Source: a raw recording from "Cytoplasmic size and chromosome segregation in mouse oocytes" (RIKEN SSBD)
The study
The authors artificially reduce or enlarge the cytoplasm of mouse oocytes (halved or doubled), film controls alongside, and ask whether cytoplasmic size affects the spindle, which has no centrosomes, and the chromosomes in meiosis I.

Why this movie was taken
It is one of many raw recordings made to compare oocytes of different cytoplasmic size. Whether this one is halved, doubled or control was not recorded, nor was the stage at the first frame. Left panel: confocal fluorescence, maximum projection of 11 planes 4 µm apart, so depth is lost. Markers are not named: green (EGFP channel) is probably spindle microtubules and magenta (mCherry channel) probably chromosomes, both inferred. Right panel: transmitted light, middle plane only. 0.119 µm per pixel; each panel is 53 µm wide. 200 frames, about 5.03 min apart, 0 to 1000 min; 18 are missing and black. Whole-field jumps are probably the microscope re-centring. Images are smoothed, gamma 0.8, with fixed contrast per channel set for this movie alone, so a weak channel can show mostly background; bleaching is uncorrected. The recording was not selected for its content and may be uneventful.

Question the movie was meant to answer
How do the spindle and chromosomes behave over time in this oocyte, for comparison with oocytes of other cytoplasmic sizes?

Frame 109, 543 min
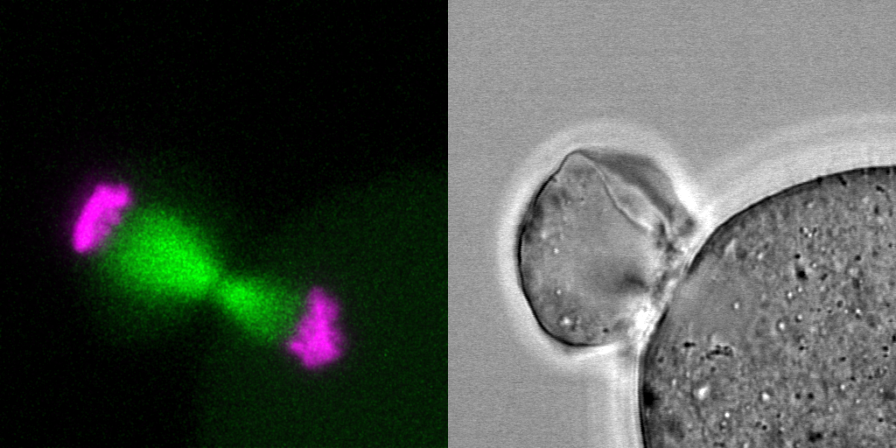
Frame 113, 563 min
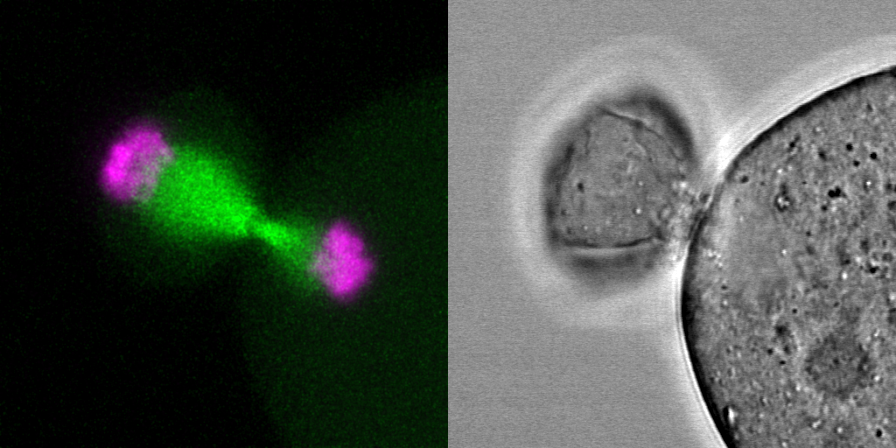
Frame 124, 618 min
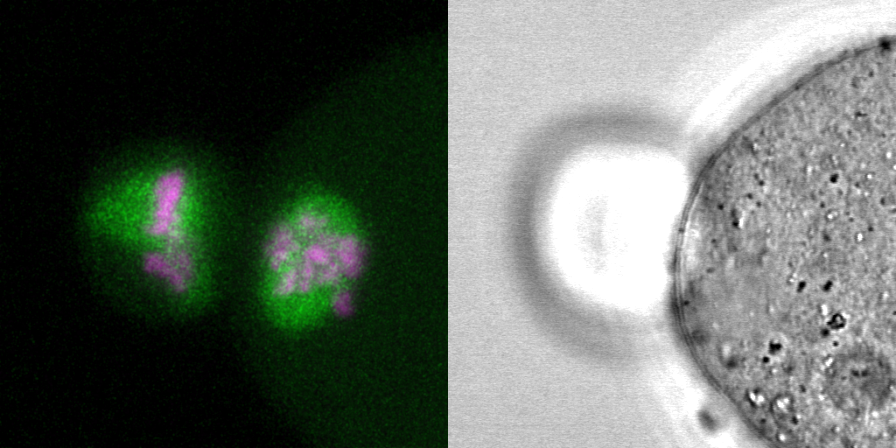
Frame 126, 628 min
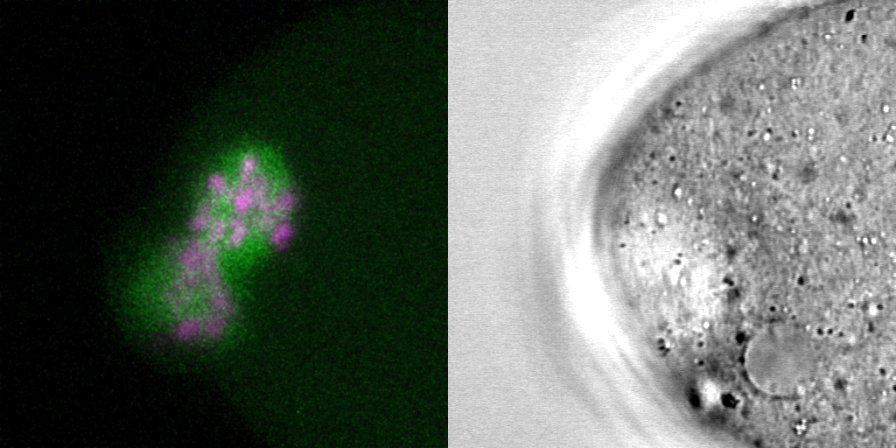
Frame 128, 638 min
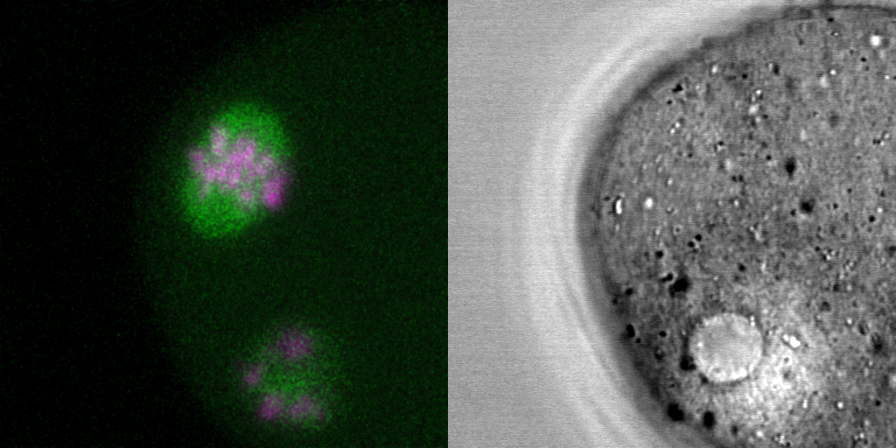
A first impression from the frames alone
Polar body regrows microtubules around its chromatin at the same time as the oocyte, giving a built-in small-volume comparison. Seen: from 593-598 min the probable microtubule marker forms a cap on the outer side of the polar body's chromatin, while the oocyte's chromosomes ring a new microtubule mass. At 618 min signal flanks a chromatin bar and a clump; at 628 min the chromatin looks like an open ring around microtubules. Inference: both compartments probably share M-phase activity. The polar body (about 23 µm) holds roughly 6% of the volume of a 60 µm oocyte, assuming spheres. It received a matching chromosome set and much of the same spindle, so the pair tests cytoplasmic size within one cell lineage. The oocyte reached a two-sided spindle with a plate, whereas the polar body was not shown to.

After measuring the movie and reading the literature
Polar body rearranges spindle while egg builds one
After the egg pinches off its small sister cell, leftover spindle fibres there rearrange around the chromosomes without a measurable gain while the egg builds a new spindle; in two of three such divisions the small cell did make a full two-ended spindle.

The main polar body did not gain measurable spindle signal, so the title's 'regrows' is not shown in this movie. Shared cell-cycle activity, marker identity and 3D volumes cannot be tested with these data.

A mouse oocyte that finishes meiosis I goes straight into meiosis II. Does its first polar body do the same?

In this movie the bridge parts around frame 116. Until then the polar body's probable microtubule signal is the inherited half of the central spindle, on the oocyte side of a chromatin crescent. By frame 121 the share beyond the chromatin has gone from 2% to 39% and the chromatin has opened into separate bodies. Meanwhile the oocyte's spindle signal rises 2.9-fold, while the polar body's falls by a quarter and then stays level. What is seen is rearrangement in one cell and growth in the other, at the same time. Rotation and projection may exaggerate the cap. The ring at 628 min falls where the two cells overlap and should be ignored.

Three of the four movies contain a polar body, and in all three the signal ends up among separated chromosomes. Two of three gain signal: in L33 4.5-fold, beside a 2.9-fold rise in the oocyte; in L13 by roughly 30-50%, less securely because the signal varies with orientation. The same two form bipolar spindles with plates, about 60 min (L13) and 85 min (L33) after the bridge parts. Plate-like geometry holds in 65 of 68 and 47 of 58 later frames, to the end of each movie, with no chromosome separation. The first polar body left view at about 65 min, so its missing plate says nothing about ability. L1 never divides in the frames viewed.

As a built-in test of cytoplasmic size the pair is weak. The polar body inherits most of the central spindle, and cortex, depth and marker level differ. The smaller cell aligned its chromosomes later in L33 but not in L13. The polar-body spindle was longer than its oocyte's in L13, but L33's later median was only 17 µm. Two cells pointing different ways support no size effect.

The nearest paper I opened describes direct entry of the oocyte into metaphase II with Cdk1-dependent condensed chromosomes, without a polar-body spindle in the passages read. The record's abstract is silent, and the full source paper could not be read. What remains new is a small set of live, paired recordings of an event that is, from general knowledge, expected in mice.

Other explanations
(a) Main PB: leftover central spindle sliding and rotating with no new polymerisation. For: level-to-falling total, PB rotation. Against: separated chromosomes surround green, as in the two PBs that gain signal. About 20% here; under 5% for L33 and L13. (b) Projection artefact: true for f125-127 overlap; cannot make signal on both sides in f118-124, where the cells are apart, but a depth tilt could exaggerate the cap. About 5%. Display scaling: one fixed scale per movie, frames measured on the same scale; saturation could hide peak values only at the brightest early bridge. (c) Small PB cannot make a bipolar spindle: only the smallest PB (22 µm) lacks a plate, but it was lost about 65 min after the bridge parted (f116 to f129), near or before plates in the others (about 60 min L13, 85 min L33). Untested, about 10%. (d) Clean cytoplasm-size test: confounded by unequal spindle inheritance (main 4673 PB against 1567 oocyte at f114), cortex, marker concentration and depth. L33 f129-132: chromosome axial spread PB 3.4-3.6 against oocyte 2.3-2.4 µm, slower in the small cell; L13 f127-131: 1.8-2.4 against 2.5-2.7 µm, not slower (partly cropped). The two disagree: about 5%.

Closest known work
Nearest opened: PMC4418673 (passages): mouse oocytes enter meiosis II directly after first polar body extrusion, with rapid bipolar spindle reassembly and Cdk1-dependent condensed chromosomes. Same transition; the passages read concern the oocyte, not a spindle inside the PB. PMC7253481 (passages; same laboratory): MII cytoplasm supports kinetochore-independent bipolarisation; no PB spindle in the passages read. PMC12800424 (passages): halved or doubled cytoplasm in embryos; different stage, PB not used as a comparison in the passages read. PMC8962687 (passages): large PBs after LRRK2 loss; no PB spindle in the passages read. PMC3164815 (polar-body review, a lead from memory): not in the open collection. Left as new: live paired views of PB and oocyte spindles, 3 divisions, 2 with PB plates. That mouse first PBs can carry an MII-like spindle is general knowledge, not verified here.

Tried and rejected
Net regrowth in the main PB: came out negative. Dip then regrowth in L13: depends on the method, dropped. Frames 125-127: overlap. PB after f129: out of view. Missing plate as failure: view too short. Post-anaphase oocyte circle fits: unstable. 'Two masses' flagged in L33 f137-139 lie about 37-40 µm apart and are PB plus oocyte, not anaphase. Faster plates in the smaller cell: L13 and L33 disagree. Size scaling of spindle length: L13 and L33 disagree. The 11 L33 and 3 L13 frames that were not plate-like include end-on views, but this was not separated from loss of alignment.

